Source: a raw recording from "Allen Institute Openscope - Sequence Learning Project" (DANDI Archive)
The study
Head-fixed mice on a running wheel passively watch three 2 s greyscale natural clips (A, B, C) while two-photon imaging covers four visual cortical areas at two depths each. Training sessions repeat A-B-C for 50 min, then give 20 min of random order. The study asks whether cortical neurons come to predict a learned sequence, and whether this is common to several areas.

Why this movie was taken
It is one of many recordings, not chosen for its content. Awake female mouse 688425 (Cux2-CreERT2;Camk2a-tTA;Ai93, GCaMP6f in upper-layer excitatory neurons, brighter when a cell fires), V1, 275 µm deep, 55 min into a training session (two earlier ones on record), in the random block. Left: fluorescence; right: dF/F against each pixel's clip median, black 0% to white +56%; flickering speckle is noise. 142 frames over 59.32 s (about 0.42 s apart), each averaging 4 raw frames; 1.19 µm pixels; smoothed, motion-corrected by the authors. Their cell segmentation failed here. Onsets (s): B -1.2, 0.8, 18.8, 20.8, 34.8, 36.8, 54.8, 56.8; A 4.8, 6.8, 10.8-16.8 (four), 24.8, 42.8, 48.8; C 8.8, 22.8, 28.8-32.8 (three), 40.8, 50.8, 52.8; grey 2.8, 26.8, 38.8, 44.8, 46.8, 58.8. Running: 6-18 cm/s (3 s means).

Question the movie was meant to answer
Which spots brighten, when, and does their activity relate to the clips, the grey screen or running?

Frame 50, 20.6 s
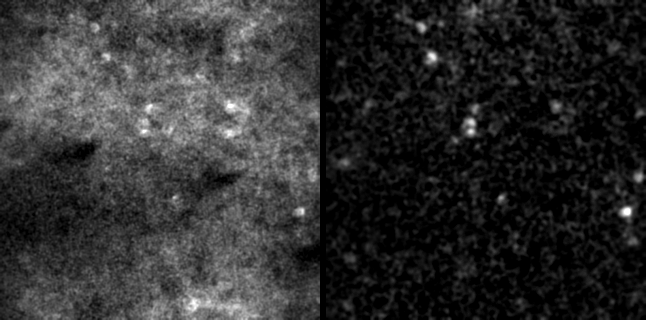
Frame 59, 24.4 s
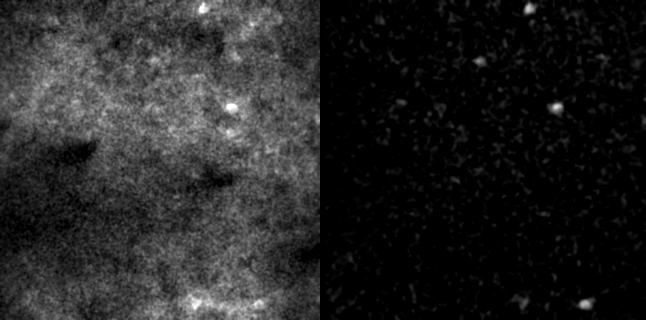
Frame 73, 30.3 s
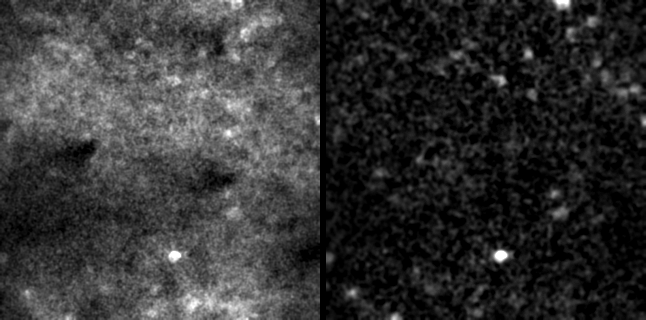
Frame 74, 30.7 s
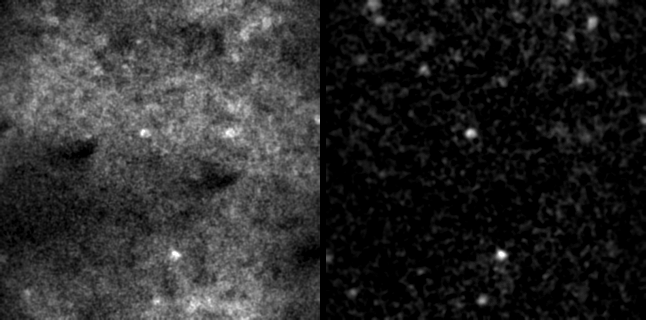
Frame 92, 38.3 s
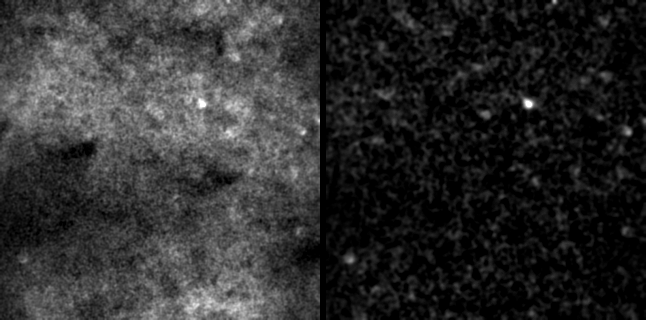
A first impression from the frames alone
An end-of-B neuron carries its firing into C at the clip's only learned B-to-C transition. Seen: one site brightens at the very end of B in at least three passes. It is moderate at 20.6 s (1.8 s into B, not recorded in my notes), strong from 22.7 s and moderate at 38.7 s (1.9 s into B). After 22.7 s it stays strong to 0.8 s into C and fades by about 24.4 s. After 38.7 s, when grey follows, it drops within a frame or so. From the listed onsets, 22.8 s is the only B-to-C change here, and B-C is part of the trained order. Established: one brief GCaMP6f transient normally fades faster than the 22.7-24.4 s episode, so it probably spiked repeatedly. Inference: the cell could signal the end of B and be sustained when the expected clip arrives. Features shared by late B and early C, or arousal, explain it equally well. There is only one B-to-C event.

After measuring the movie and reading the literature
"B-to-C" neuron is probably an irregular burster
A mouse visual-cortex cell stayed bright for about two seconds across one B-to-C clip change, but it answered only 3 of 8 B endings, and two days earlier the cell at the matching place fired in just 4 of 10 B-to-C changes and as often at the other changes, so there is no evidence that it learned to predict C.

The test that the idea needs, many B-to-C trials against B followed by other things in the random block, cannot be run: this excerpt has one B-to-C change and no B-to-A.

The brightening is real. The cell rises 16% at 20.6 s and 34% at 22.7 s, stays at 24-36% to 24.4 s, then falls; at 38.7 s it reaches 25% and is at 8% one frame later, when grey follows. Motion is at most 0.25 px and the footprint is a whole soma. Repeated spiking is a fair inference. Because each frame averages 0.42 s, the 22.7 and 38.7 s frames may belong to the switch rather than to the end of B.

The label "end-of-B neuron" is weaker. Only 3 of 8 B endings were answered; the late-B bias reaches p 0.0075 if chosen beforehand and 0.13 if searched for. The same spot rises at 8.0 and 10.9 s, around A, probably from an overlapping source; 10.5 s is undecided. Across the field, B drives more sites than chance at both its start (10 sites) and its end (13 of 151), so some drive by B content is ordinary. At the 22.8 s change five other active sites stopped within a frame; the long episode was this cell's alone.

Two days earlier, in fixed A-B-C order, the field matches (shift 29-30 px, local correlation 0.93). The matching soma was quiet for 19 s, then burst for seconds, jumping in C, mid-B, at B onset, in C and at A onset. It was active soon after 4 of 10 B-to-C, 4 of 10 C-to-A and 4 of 10 A-to-B changes. It showed no locking to the 6 s cycle (p 0.93), although the same test found locking in 29 of 137 sites. Two bursts came while the mouse stood still.

Evidence on the other side: the one B-to-C episode was this cell's longest here; in the earlier movie activity rose across one B-to-C change (36.8 s), and before running began late B plus C exceeded the rest (11.6% against 3.2%, two bursts). Several jumps followed a clip onset closely. State differed between the days, running has r = 0.32 (p 0.06) here, and learning between the sessions is possible.

Seen: one long episode, unreliable late-B firing, unlocked bursts in one earlier minute. Inferred: same cell across days. Untested: cause, pupil, learning. Nearest opened paper: variable episodic V1 responses to natural movies (PMC8397750), with shorter and better-timed episodes; sustained activity after sequence training is in PMC10849505. A true episode, an unsupported reading, low interest.

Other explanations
1. Visual, unlearned: late-B content followed by C content, or the switch itself (about 18%). For: frames at 22.7 and 38.7 s lie at switches; B drives many sites. Against: no response in early C after A, grey or C (6 other observed C onsets give nothing early, and 40.8 s only 4%); fixed-order B-to-C changes answered in 4 of 10.
2. Running or arousal (about 8%). For: r = 0.32, p 0.06 here; the 34.9 s burst in the other movie follows running onset. Against: r = 0.07 there, with bursts at 19.4 and 23.6 s while still. Pupil untested.
3. Learned B-to-C prediction (about 3%). For: the only B-to-C gave the longest event of this cell, and 38.7 s followed by grey was short. Against: 1 trial; 5 of 8 B endings unanswered; no B-to-C excess in ten trained changes two days earlier. Learning in between is not excluded.
4. Artefact or contamination (about 1% for the main episode). Shifts <=0.25 px; ring changes 2-5% against 34%; lower cell at baseline; complete soma-shaped footprint. An overlapping source does probably explain 8.0 and 10.9 s.
5. Epileptiform events of Ai93 lines (<1%): expected to be widespread; this is one soma (passages only).

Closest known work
Nearest, PMC8397750 (opened): V1 responses to repeated natural movies are sparse episodes with large gain changes between trials and weeks. Same: unreliable episodic firing. Differs: no clip order; episodes short (about 0.6 s) and precise in time, unlike these multi-second, unlocked bursts. 
PMC8397766 (opened): V1 neurons gain and lose natural-movie response peaks across sessions. Same: cross-day change. Differs: one 30 s movie, no sequence.
PMC10849505 (opened): L2/3 V1 after four days of ABCD gratings; sustained response at an omitted element, no significant substitution error, more cells peaking at onset or just before the next transition. Same: late-element and sustained activity. Differs: averages over cells and trials, 250 ms gratings; here the trained clip arrived.
PMC8060029 (opened): spikes against fluorescence in the same line. PMC5604087 (opened): epileptiform events, 1 of 7 Cux2 mice. PMC9981605 (not opened): expectation violation enhances V1 encoding.
Left as new: only a single-cell instance of variable bursting; no new principle.

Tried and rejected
"Many cells prefer late B": narrowed. Sites active in >=3 of 8 B showings: 13 of 151 late in B (circular null mean 2.5, max 11, p 0.008), but also 10 at B onset (null 1.2, p 0.008) and 6 in each middle window (p 0.07, 0.10); so B, at its start and end, and late C (9, null 1.6), drive the field. The 13 include this site, and sites are peak detections, not verified cells.
Persistence at the one B-to-C change: of 6 active sites this one lasted 4 frames, the others 0, 0, 0, 1, 1; so the pooled B-C mean of 1.0 frame (against B-B 0.6, B-grey 0.2, C-C 1.0, C-B 0.9) is mostly this cell. No field-wide B-C effect.
Running correlation. Matching the 180 µm movie (NCC <=0.25). Three remaining movies are other mice and areas; not opened. Decay constants not found in passages read.
Averaging: 4 raw frames per 0.42 s frame. If listed times mark the start, the 22.7 and 38.7 s frames mostly follow the switches; convention unknown. Excerpting 59 s leaves one B-to-C trial and alone makes the contrast look special. Smoothing, ring subtraction and the clip-median baseline cannot create a 34% soma-shaped rise.

